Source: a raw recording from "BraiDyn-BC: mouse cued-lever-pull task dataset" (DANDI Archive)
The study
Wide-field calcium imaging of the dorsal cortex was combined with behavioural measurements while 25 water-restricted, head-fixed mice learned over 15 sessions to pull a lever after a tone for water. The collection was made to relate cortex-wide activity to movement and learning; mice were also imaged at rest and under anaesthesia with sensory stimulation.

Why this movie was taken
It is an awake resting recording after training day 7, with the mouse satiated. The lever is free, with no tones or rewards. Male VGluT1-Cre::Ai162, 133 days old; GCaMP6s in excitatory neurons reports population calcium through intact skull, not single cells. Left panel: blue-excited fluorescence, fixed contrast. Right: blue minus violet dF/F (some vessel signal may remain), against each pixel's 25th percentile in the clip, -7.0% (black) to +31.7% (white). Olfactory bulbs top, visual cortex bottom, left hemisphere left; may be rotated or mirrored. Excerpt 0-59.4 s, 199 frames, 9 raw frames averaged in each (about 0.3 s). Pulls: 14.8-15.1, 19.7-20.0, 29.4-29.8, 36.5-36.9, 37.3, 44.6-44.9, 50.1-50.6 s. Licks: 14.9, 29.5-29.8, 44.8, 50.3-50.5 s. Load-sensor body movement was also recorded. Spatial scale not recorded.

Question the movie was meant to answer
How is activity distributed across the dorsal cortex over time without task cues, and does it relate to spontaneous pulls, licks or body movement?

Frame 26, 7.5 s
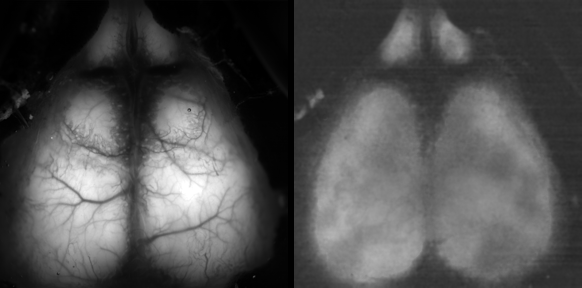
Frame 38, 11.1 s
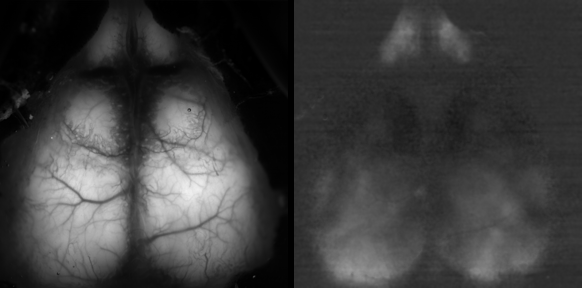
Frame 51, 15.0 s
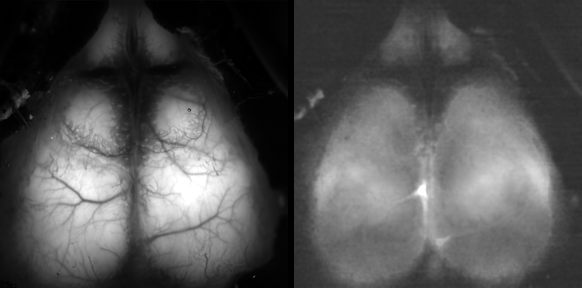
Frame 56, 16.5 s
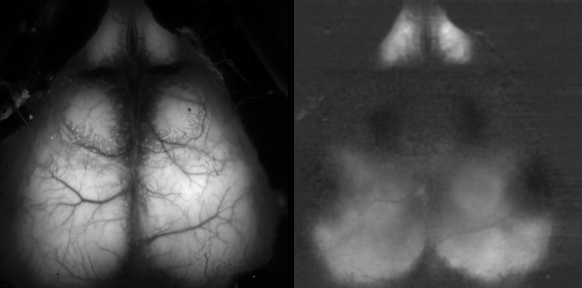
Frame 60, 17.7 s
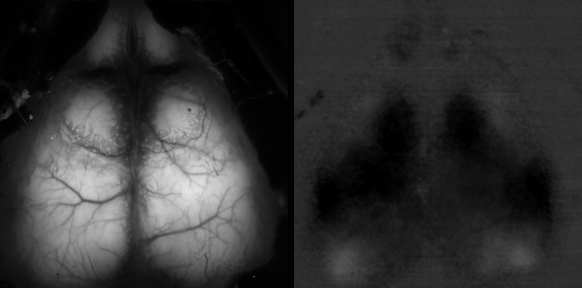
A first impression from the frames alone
Widespread activations recur about every 7 s, with or without a lever pull. In the notes, widespread rises start at about 0.9 (weaker), 7.5, 14.7, 22.5 (weak), 29.4, 36.6, 44.7, 50.4 and 58.5 s. The intervals are 6.6, 7.2, 7.8, 6.9, 7.2, 8.1, 5.7 and 8.1 s, mean about 7.2 s. Five of the seven pulls fall on or beside these events, but 0.9, 7.5, 22.5 and 58.5 s have no pull. The cycle of low, frontal rebuild, burst and posterior handover could reflect a slow arousal rhythm, or a refractory trough that sets the earliest next bout, so that pulls ride on an internal cycle. Slow fluctuations near 0.1 Hz are known for arousal and vasomotion. The event at 19.8-20.1 s does not fit, and including the weak events was my choice.

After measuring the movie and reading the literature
Cortex-wide bursts every ~7 s accompany body movement
In one minute from one resting mouse, most of the cortex lit up about every seven seconds, sometimes without a lever pull, but all eight bursts found by a fixed threshold came with body movement, so no separate brain clock is shown.

Most of the dorsal cortex of this resting mouse brightens together in repeated bursts. That is real: 7 of the reader's 9 onsets carry at least 98% of cortical pixels above 5%, and uncorrected blue fluorescence shows the same trace (r=0.90). Averaging or projection could not make a 7-s rhythm, but a one-minute excerpt can flatter one.

The decisive tests, a full ten-minute session with pupil and fine-time movement across mice, cannot be run here, and the tests that could be run partly go against an internal clock. The reader's near-clock spacing (CV 0.11) loosens to 0.28-0.41 with fixed thresholds. The two weak events counted are no more widespread than the one left out. A repeating-lag test does find 7.2 s (p=0.003-0.005), yet the first half of the clip has no clear 7-s peak and the second half does. Several tests were tried without correction.

The main correction is to "with or without a lever pull". Bursts occur without pulls, but in this movie all 8 threshold-detected bursts coincide with raised body movement; none of 29 time-shifted load traces does as well. The load trace has its own 0.133 Hz peak, and after regressing it the 7-s rhythm is no longer significant (p=0.60). I therefore read the bursts as movement bouts with their cortical activity, recurring loosely at 7 s. Cause and direction are untested: an arousal drive could set both, and because both traces share a period, regression cannot separate true coupling from shared rhythm (R2 0.44 against a shifted maximum of 0.45).

Repeats are thin. No other movie shows a significant 7-s rhythm (0 of 5). In one of two task movies of the same mouse the rhythm is 4.5 s (p<0.001), near its 4.55-s pull spacing, so the pace is not fixed. Mouse #73, which never pulled, is mixed: spacing averages 7.5 s but the comb is not significant (p=0.20), only 4 of 8 bursts have high load, and the rank correlation with load is -0.04. Movement coupling is thus firm in the main movie and #66 by event count, not in every mouse.

A blood-flow origin is unlikely, since the violet-like remainder is smaller and later. A strict refractory trough is contradicted by events 2-3 s after a trough or burst.

The source paper, in the passages read, plots only pull rates at rest (caption). The nearest paper, PMC9671502, already links slow cortex-wide oscillations to repetitive lever pulls. What is left as new is one minute of a 7-s pace in one satiated mouse.

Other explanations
Not mutually exclusive.
1) Internal arousal cycle driving both movement and cortex: about 20%. For: comb 7.2 s; hint in #73, whose bursts fit load poorly. Against: no significant repeat in 2 resting mice, weak in the first half, other pace in the task. Pupil test not possible here.
2) Refractory trough setting the next bout: about 10%. For: undershoots to -2 to -5% after several bursts. Against: the 19.7 s pull raised cortex to 8% about 2 s after the 17.7 s trough; the 7.5-11 s event is double-peaked; 27.3 s follows 24.3 s by 3 s.
3) Chance regularity in red noise plus choosing events: about 35% for the regularity itself. For: CV 0.11 becomes 0.28-0.41 blind; first half not periodic; several tests tried. Against: comb p=0.003-0.005.
4) Blood flow as main source: about 5%. The violet-like remainder also peaks at 0.134 Hz, but is smaller (SD 2.3 vs 5.2%) and follows inversely by 0.6 s; blue alone shows the bursts. Subtraction does add to burst size.
5) Image motion: about 3%. Residual shift SD 0.05 px against broad 12-19% rises.

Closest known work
NEAREST: PMC9671502 (opened, passages). Same: widefield calcium, self-initiated lever pulls at preferred phases of slow oscillations, which the authors say are "likely enforced by repetitive and stereotyped recent lever pulls". Differs: rewarded task with 3-s lockout, session-average power mostly 0.2-0.6 Hz. Left as new: only a ~7-s pace at satiated rest, in one minute of one mouse.
PMC8802326 (opened, passages): fidgets are prime drivers of spontaneous neural and haemodynamic fluctuations. Differs: how-to/review; no 7-s interval found.
PMC10592480 (opened, passages): pan-cortical activity in behaving mice, including frontal fluctuations with minimal movement. Differs: locomotion; no interval test found.
PMC10238096 (opened) and PMC13326863 (opened): twitch and whisk bouts mark arousal. Differ: no cortex-wide 7-s rhythm found.
PMC9512619 (opened): fidgets broadcast across visual areas; cellular.
PMC5648115 (opened): awake GCaMP spectra; no behaviour measured.
PMC11209646 (abstract only): global cortical voltage correlates with arousal.

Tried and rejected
Peak counting by prominence: too many small peaks (mean 1.8-3 s). Edge/background brightness as motion proxy: load r=0.10-0.16. Residual y-shift: |r| with load 0.61-0.81 in the three #105 movies, 0.42 in #73, 0.05 in #66; lags calcium by about 0.6 s in #105, may be mechanical or haemodynamic, so not used for causal order. Pull-phase test not run: with 6 pull bouts that are themselves movement it would be circular. Pull-bout regularity in main: mean 7.06 s, CV 0.28, p=0.02, but from 6 bouts. A check's output was truncated for later task movies and those spectra were not used. A check failed on syntax and was rerun as a check. A check: search limit reached.
Processing check: 9-frame averaging (0.3 s) and a fixed per-pixel 25th-percentile baseline cannot create a 7-s rhythm; violet subtraction enlarges bursts but blue alone has them. The 59.4-s excerpt of a 600-s session can make chance regularity look like a clock; 2-s load bins hide order.

